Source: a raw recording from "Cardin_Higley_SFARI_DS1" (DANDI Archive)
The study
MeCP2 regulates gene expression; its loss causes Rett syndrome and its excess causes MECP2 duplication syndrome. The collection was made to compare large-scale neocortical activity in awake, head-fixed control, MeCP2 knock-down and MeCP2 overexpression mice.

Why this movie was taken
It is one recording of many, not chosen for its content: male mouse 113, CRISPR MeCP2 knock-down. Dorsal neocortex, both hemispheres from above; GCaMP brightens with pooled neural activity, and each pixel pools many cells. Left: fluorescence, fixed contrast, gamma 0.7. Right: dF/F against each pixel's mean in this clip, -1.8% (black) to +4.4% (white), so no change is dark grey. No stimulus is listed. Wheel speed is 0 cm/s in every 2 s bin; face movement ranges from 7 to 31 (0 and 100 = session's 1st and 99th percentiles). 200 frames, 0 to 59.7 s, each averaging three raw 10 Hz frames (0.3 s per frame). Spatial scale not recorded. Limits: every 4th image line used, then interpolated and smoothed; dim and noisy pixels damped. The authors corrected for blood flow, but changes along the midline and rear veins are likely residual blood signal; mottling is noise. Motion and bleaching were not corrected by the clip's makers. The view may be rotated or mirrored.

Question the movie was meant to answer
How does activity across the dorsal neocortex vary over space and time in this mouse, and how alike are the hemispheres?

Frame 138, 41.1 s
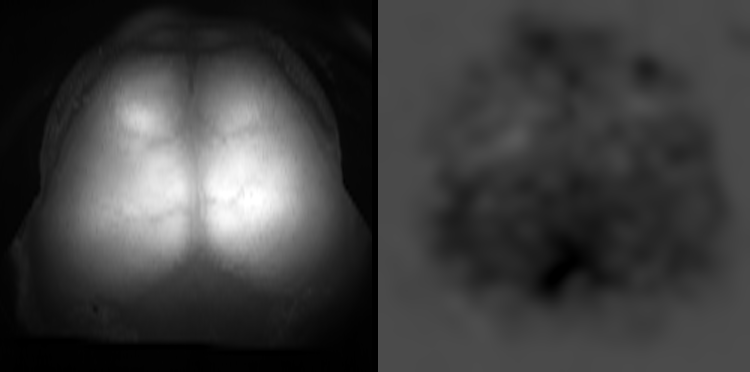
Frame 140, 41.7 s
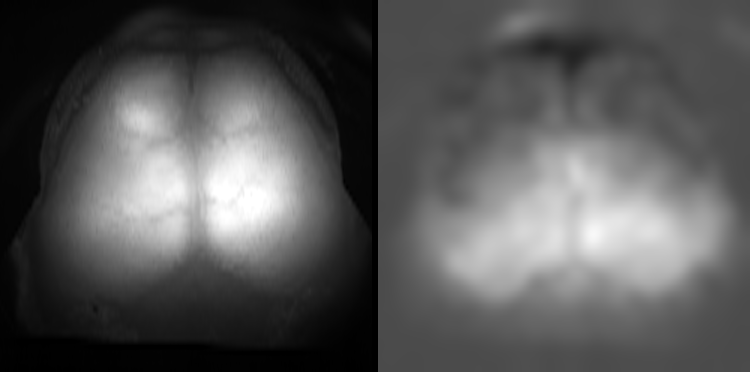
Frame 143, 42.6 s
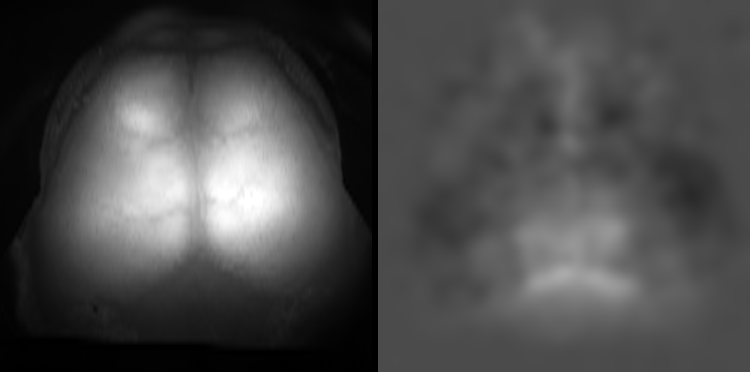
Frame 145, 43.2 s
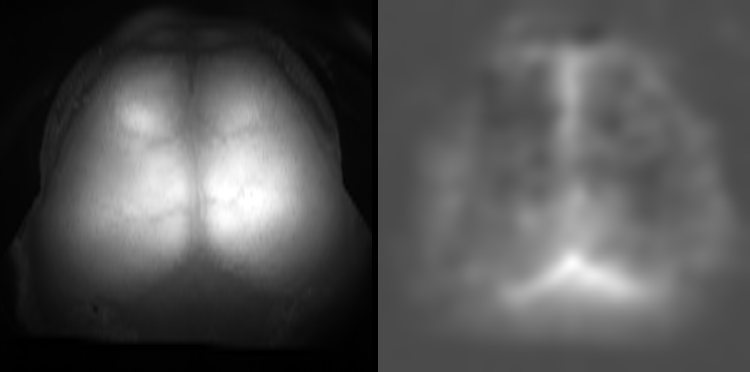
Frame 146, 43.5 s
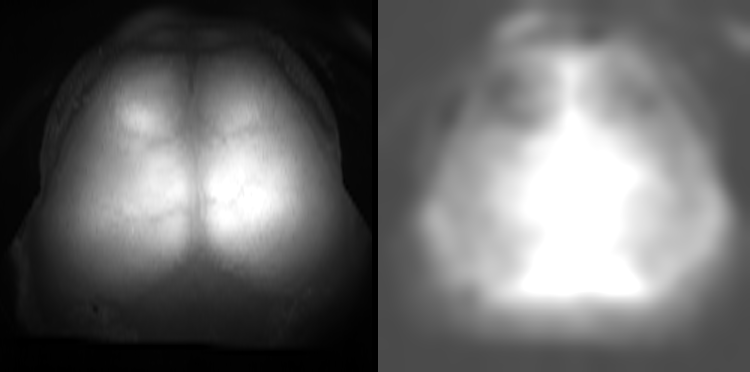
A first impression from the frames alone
A large, abrupt bilateral posterior burst in a still mouse, outside the clip's facial-movement peak. Seen: both hemispheres are low at 41.1 s, near average at 41.4 s and about 3-4% raised posteriorly at 41.7 s. The front edge of the active zone is fairly sharp, and frontal cortex stays near average. The posterior sagittal sinus and confluence are dimmer than the cortex beside them, so a vessel-led artefact is a poor fit for the core. By 42.6 s only paired medial patches remain. The highest face-movement bin of the clip begins at 34 s, so this event is not the largest facial movement. Inference: it could be an internally generated posterior network event, such as a hippocampus- or thalamus-linked burst, an offline-like event in quiet wake, or an abnormal synchronous discharge. MeCP2 deficiency is known to favour hyperexcitability in mouse models, but a still control mouse also shows posterior pulses, so amplitude and rate are what need testing. A brief body movement not captured by wheel or face is the main alternative.

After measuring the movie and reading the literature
Rear-cortex flash in a still mouse
In one motionless MeCP2 knock-down mouse the rear part of both brain hemispheres lit up together for about a second, more strongly than in any of five other clips, although a motionless control mouse showed a weaker, similar-looking burst.

The trigger and cause of this burst cannot be tested with these clips: the calcium-independent channel, frame-rate body video and LFP are missing. What can be tested is whether it is there, and it is. Between 41.1 and 41.7 s the rear of both hemispheres went from about 0.8% below the clip mean to about 3% above, while frontal cortex stayed within 0.5%. The sides mirror each other (r=0.97), the raw panel agrees, and the image did not move. Its posterior selectivity is the largest in 1 of 6 movies, 2.38-2.58% against at most 1.74% elsewhere, with ROI placement varied. Its amplitude alone is not: this mouse's running clip reaches about 5%.

The first description needs narrowing. The front border is graded. The sinus strip rises as much as medial cortex, and the confluence jumps in the same frame and keeps rising, so the vein comparison does not exclude a blood contribution. The better arguments for calcium are the rise within one 0.3 s frame and the spread across lateral posterior cortex (inference). The excerpted window also omits a larger, vein-heavy rise at 43.5 s.

The face index is low (10) in the bin holding the onset and higher (21) in the next. Posterior dominance correlates with face-movement increase in this clip (rho 0.41), but in none of the other five significantly. A small twitch is neither shown nor excluded.

Is it peculiar to knock-down? Weaker pulses occur at 8.7 and 38.1 s in the same clip, and the still control has one convincing match at frame 44, which also shrinks to midline patches. I had counted more template hits in that control than here, but falling and reversed templates score almost as often there, so I draw no rate from it. By the strict count this clip has three rises and no falls; the control has four of each. Kinship with an ordinary posterior burst therefore rests on shape in few events, and I put it at 55%. Equally, this mouse's second clip and both other knock-down mice lack an event of this size (0 of 3 clips), so a MeCP2 effect is unsupported.

The nearest paper I opened reports brief parietal-retrosplenial, retrosplenial and visual bursts in resting Shank3b-study mice. Beyond that, what is left is one outsized example in a MeCP2 knock-down mouse and a broad rise about 1.8 s later, seen after 3 of 3 pulses in this clip but after 0.9 s in the control. No source paper was found. Whole-session event counts by animal, aligned to frame-rate video and the violet channel, would decide it.

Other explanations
Triggers overlap with the best explanation, so these do not sum to 1.
1. Twitch or arousal shift as trigger (about 35%). For: face index goes 10 to 21 across the bin edge just after onset; posterior dominance correlates with face-movement increase in this clip (rho 0.41, p 0.028, 0 of 27 circular shifts as large). Against: the event's own bin is calm and its increase is -9, and in the other five clips the correlation is positive in 4 but significant in 0. In KD113's other clip a posterior-weighted rise at frames 87-89 comes around the start of a run. Two-second bins cannot give the order.
2. Blood-flow or correction error as the core (about 10%). For: sinus strip rises as much as medial cortex, the confluence jumps in the same frame and keeps rising, and frame 146 is vein-heavy. Against: rise within 0.3 s and spread over lateral posterior cortex (blood-flow timing is general knowledge).
3. Movement, light leak or processing (about 4%). Against: see checks in observation_details. A patch outside the brain at the top follows the posterior signal (r 0.92), as scattered light would (inference).
4. Abnormal discharge from MeCP2 loss (about 7%). For: largest posterior-selective event of 6 movies, in a knock-down. Against: one event; 0 of the 2 other knock-down mice show it, nor does this mouse's second clip; about 3% is small if the reported scale of induced V1 interictal events, orders of magnitude above visual responses, applies.
5. Ripple-linked event (about 15%). Awake retrosplenial voltage mainly falls around ripples while glutamate rises. No hippocampal recording.
6. Unlisted flash or sound (about 10%). Untested.

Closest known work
Nearest, opened in passages: PMC12871110, a Shank3b resting widefield-calcium preprint. Its motifs include a transient confined to parietal and retrosplenial areas and localized bursts in retrosplenial and in visual cortex. Same: brief posterior bursts in resting mice of a neurodevelopmental model. Differs: gene, motif averages over mice. Left as new: a single larger event in a MeCP2 knock-down mouse and its broad rise 1.8 s later.
PMC6510533 (opened): bilateral ongoing activity, stronger near the midline, rapid, its effect independent of pupil-indexed arousal; task mice, no single-event account.
PMC9876570 (opened): awake ripple-aligned retrosplenial voltage and glutamate; other indicators.
PMC7096182, PMC7181800 (abstracts only): ripple-linked retrosplenial activity.
PMC13326863 (opened): brief whisks in non-running mice accompany small whole-body twitches and pupil dilation; two-photon auditory cortex.
PMC5550430 (opened): picrotoxin-induced V1 interictal events; focal, drug-induced.
PMC7213975 (opened): seizures and ictal LFP after interneuron-specific Mecp2 deletion; no widefield imaging in passages read.
PMC11116703 (opened): retrosplenial components dominate deep anaesthesia, fewer awake.

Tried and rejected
Rate comparison withdrawn. Loose template hits (gain >0.25, r >0.6) were main 9, KD113 second clip 3, control 103 22, control 106 6, KD11 5, KD115 7, but sign-reversed falls number 7, 2, 21, 7, 4, 9, and front-back reversed hits 0, 0, 8, 2, 5, 3. Every pulse also falls, so the falls are not a pure null, but the counts cannot be called pulse rates. Strict rises: main 3, control 103 4, control 106 1, others 0.
Motion, repeated frames, illumination: rejected.
Processing: three-frame averaging blurs timing below 0.3 s and smoothing spreads edges and mixes vein with cortex, but neither should create a posterior-only burst visible in the unsubtracted panel (inference). Blood correction upstream could alter amplitude and was not checkable. The clip-mean baseline only shifts the zero. A 60 s excerpt gives no rate.
A fixed delay: broad rises follow the pulses at frames 30, 128 and 140 by about 1.8-2.1 s (3 of 3, the second weak); with the event removed the lag correlation is 0.28, p 0.044. Control frame 44 is followed after only 0.9 s, and lag tests were null in both controls and KD11 but significant in KD113's other clip and KD115. Frontal signal is part of the index, so this is only a lead.

